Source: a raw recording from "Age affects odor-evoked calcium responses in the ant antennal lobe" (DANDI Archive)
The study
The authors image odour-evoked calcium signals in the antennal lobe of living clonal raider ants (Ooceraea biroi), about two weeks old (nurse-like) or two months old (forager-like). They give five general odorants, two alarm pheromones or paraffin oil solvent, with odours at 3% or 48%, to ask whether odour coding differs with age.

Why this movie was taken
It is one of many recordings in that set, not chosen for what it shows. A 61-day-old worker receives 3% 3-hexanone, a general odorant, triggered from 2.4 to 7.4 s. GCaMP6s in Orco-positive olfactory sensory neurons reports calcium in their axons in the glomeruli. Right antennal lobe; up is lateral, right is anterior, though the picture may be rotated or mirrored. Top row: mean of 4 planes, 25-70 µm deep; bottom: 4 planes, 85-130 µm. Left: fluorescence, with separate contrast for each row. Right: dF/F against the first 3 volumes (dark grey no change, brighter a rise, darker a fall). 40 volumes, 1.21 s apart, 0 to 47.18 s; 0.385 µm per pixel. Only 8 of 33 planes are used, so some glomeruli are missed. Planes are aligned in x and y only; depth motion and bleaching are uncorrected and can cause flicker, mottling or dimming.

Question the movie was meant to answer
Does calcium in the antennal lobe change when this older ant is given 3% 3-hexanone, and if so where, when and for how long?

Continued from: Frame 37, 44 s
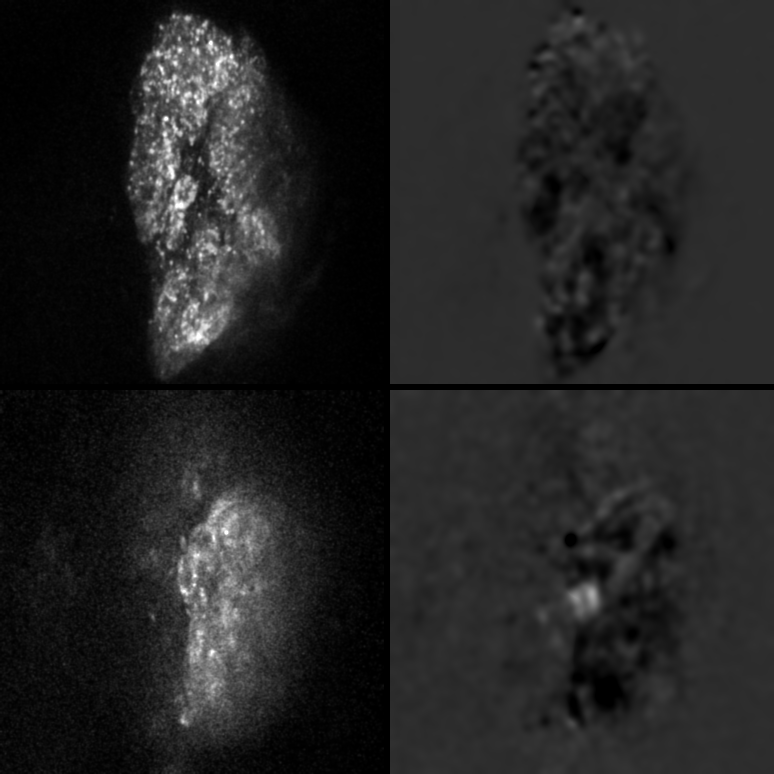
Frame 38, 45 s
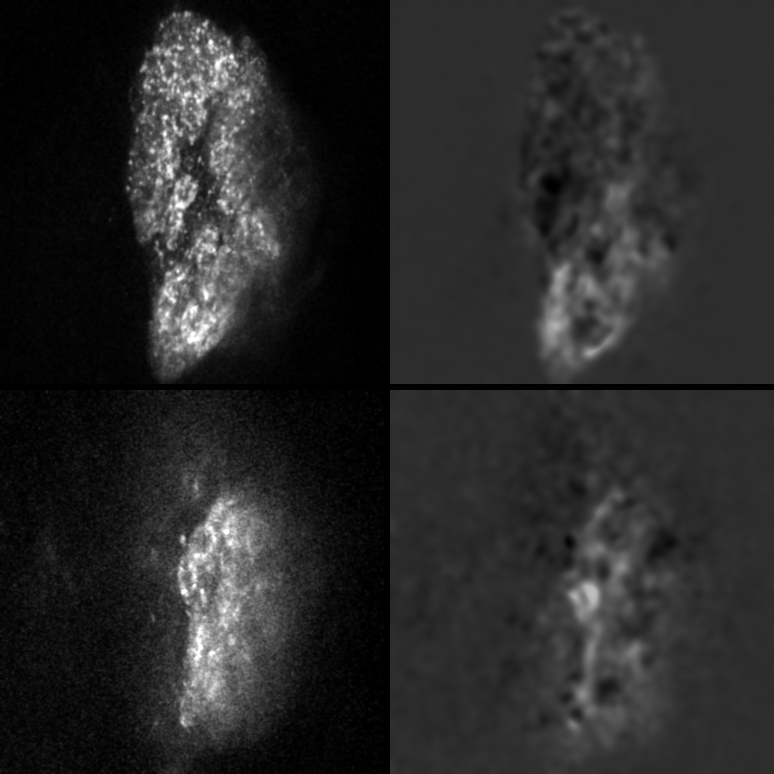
The sensory terminals abruptly gain apparent signal at both depths more than 37 s after the trigger ended, probably because the tissue moves again rather than through late odour input. In the shallow medial end, dF/F rises within one volume as a rim around the large glomerulus while its core stays near or below baseline, and the edge crescent that was dark at 44 s turns bright. Deep neuropil gains together with it, as axon endings along the posterior edge brighten.

The shallow pattern closely resembles the rise at 2 to 4 s, including the thin rim beside that glomerulus; the deep one does so less. Its return without odour strengthens the view that 3-hexanone did not cause most of that early rise. The fine axon pattern does not match the earlier one any better than other moments do, so the tissue has not simply gone back to its former position. A shared burst of firing stays possible: it too would outline glomeruli if sensory axons end mainly in their shells.

The deep lateral glomerulus does not light up as its former oval; its streak merges into mottling. The deep posterior patch persists and brightens with its surroundings, with no link to the pulse.

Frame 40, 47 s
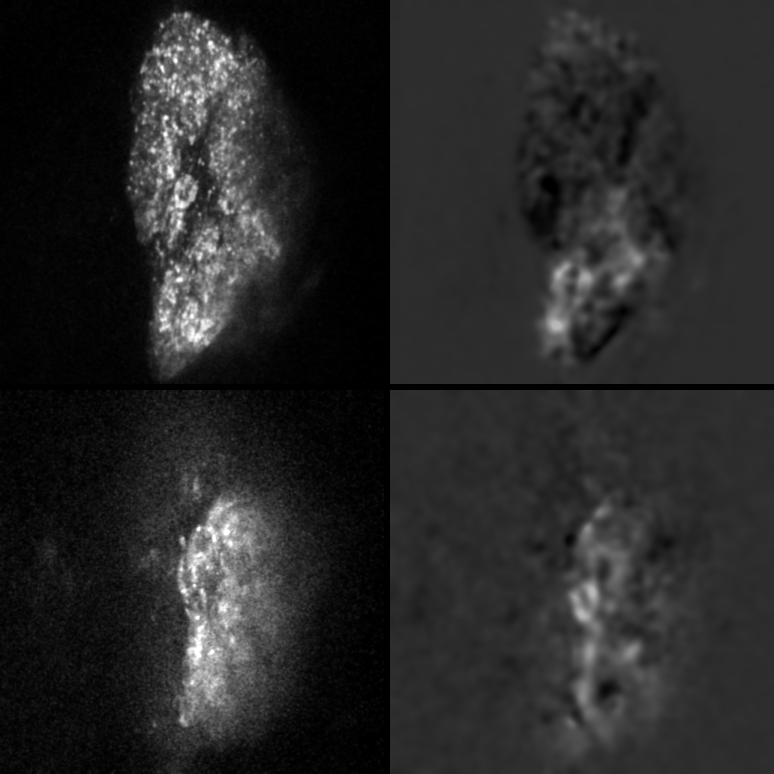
The sensory axons of the deep lateral glomerulus end the recording without a renewed response to 3-hexanone. The deep lateral end brightens faintly and diffusely at 46 s, then eases by 47 s, less than the neuropil beside it and without the former sharp oval.

The tissue is still moving. The rim beside the large medial glomerulus goes from bright at 45 s to near baseline at 46 s and dark at 47 s. A thin edge reversing sign this fast fits displacement, which supports reading much of the jump at 45 s as movement. A posterior medial spot brightens at 46 s and holds; shifted endings are likeliest, though spontaneous firing is possible. The deep posterior patch merely softens.

Overall, 3% 3-hexanone clearly drives one deep lateral glomerulus from about 4.8 s, peaking near 8.5 s, with a slow decline to about 33 s whose end movement obscures. A deep medial glomerulus that rises, peaks and declines alongside it is a probable second responder. One ant cannot show an effect of age.

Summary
Olfactory sensory neurons carry odour signals from the antenna into antennal lobe glomeruli, where those sharing a receptor generally converge. Receptor opening makes them fire, and calcium entering their terminals drives transmitter release; GCaMP6s reports this input. From 0 to 2.4 s the terminals show resting signal with diffuse shifts, mostly from tissue movement. After the trigger, axons in one deep, lateral, anterior glomerulus load with calcium: no more than their surroundings at 3.6 s, about 90% above baseline at 4.8 s, and a peak of about 130% at 8.5 s, just past the trigger's end at 7.4 s. The signal halves by about 18 s, is still clear at 25 s and is a faint streak by 31 to 33 s. By 40 s little remains, and it does not return by 47 s. A deep medial glomerulus rises and falls with it, at less than half the strength. Elsewhere, most changes cross glomerular borders or reverse. The late deep darkening largely recovers at 40 and 45 s, so depth movement explains it better than silencing or bleaching.

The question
Largely answered. Yes, calcium rises in this older ant after 3% 3-hexanone, clearly in one deep lateral glomerulus; the 4.8 to 9.7 s frames show it best. Onset falls between 3.6 and 4.8 s. The excess lasts until roughly 33 s, perhaps a few seconds longer, because the surrounding neuropil dims; 40 and 47 s show it essentially gone. A second 3-hexanone trial in this ant gives the same glomerulus, onset, peak time and long tail, and two other old ants respond at a similar place, whereas the alarm pheromone 4-methyl-3-heptanol at 3% does not light it in this ant. A deep medial glomerulus, raised from 4.8 s to at least 19 s and peaking at 8.5 s, is a probable second responder; it was not seen in the repeat, where the planes differ, and part of its excess returns with tissue movement at 45 to 47 s. A shallow medial patch from about 6 s is a possible third: movement confuses it here, but a matching patch rises in the repeat. Unsampled planes may hide others, there is no solvent comparison here, and one ant cannot address age.

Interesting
1. The responding axons keep raised calcium more than 20 s after the trigger ends, and the steadier repeat shows the same, so I am fairly sure of the long tail. Lingering ketone, sustained firing or slow calcium extrusion could cause it. In Drosophila, calcium in sensory axons can outlast an odour (PMC5960692), and some odorants keep one receptor's neuron firing for minutes (PMC4735300). Measuring odour with a photoionization detector, recording from the antenna and varying pulse length would separate these.

2. Resting signal does not predict response: the responder is indistinct at 0 s, whereas the bright shallow ring-like glomerulus shows no convincing odour response. Receptor tuning probably matters more than resting calcium or GCaMP level, but depth dims the responder, so confidence is moderate. An odour panel and a calcium-independent label would test this.

3. The ring-like glomerulus has a bright shell and a darker core, lost briefly at 25 s and back by 28 s. Sensory axons may end mainly in its shell, leaving the core to other neurites. The ring is clear, but its meaning is a guess. High-resolution stacks with synaptic and projection-neuron labels could test it.

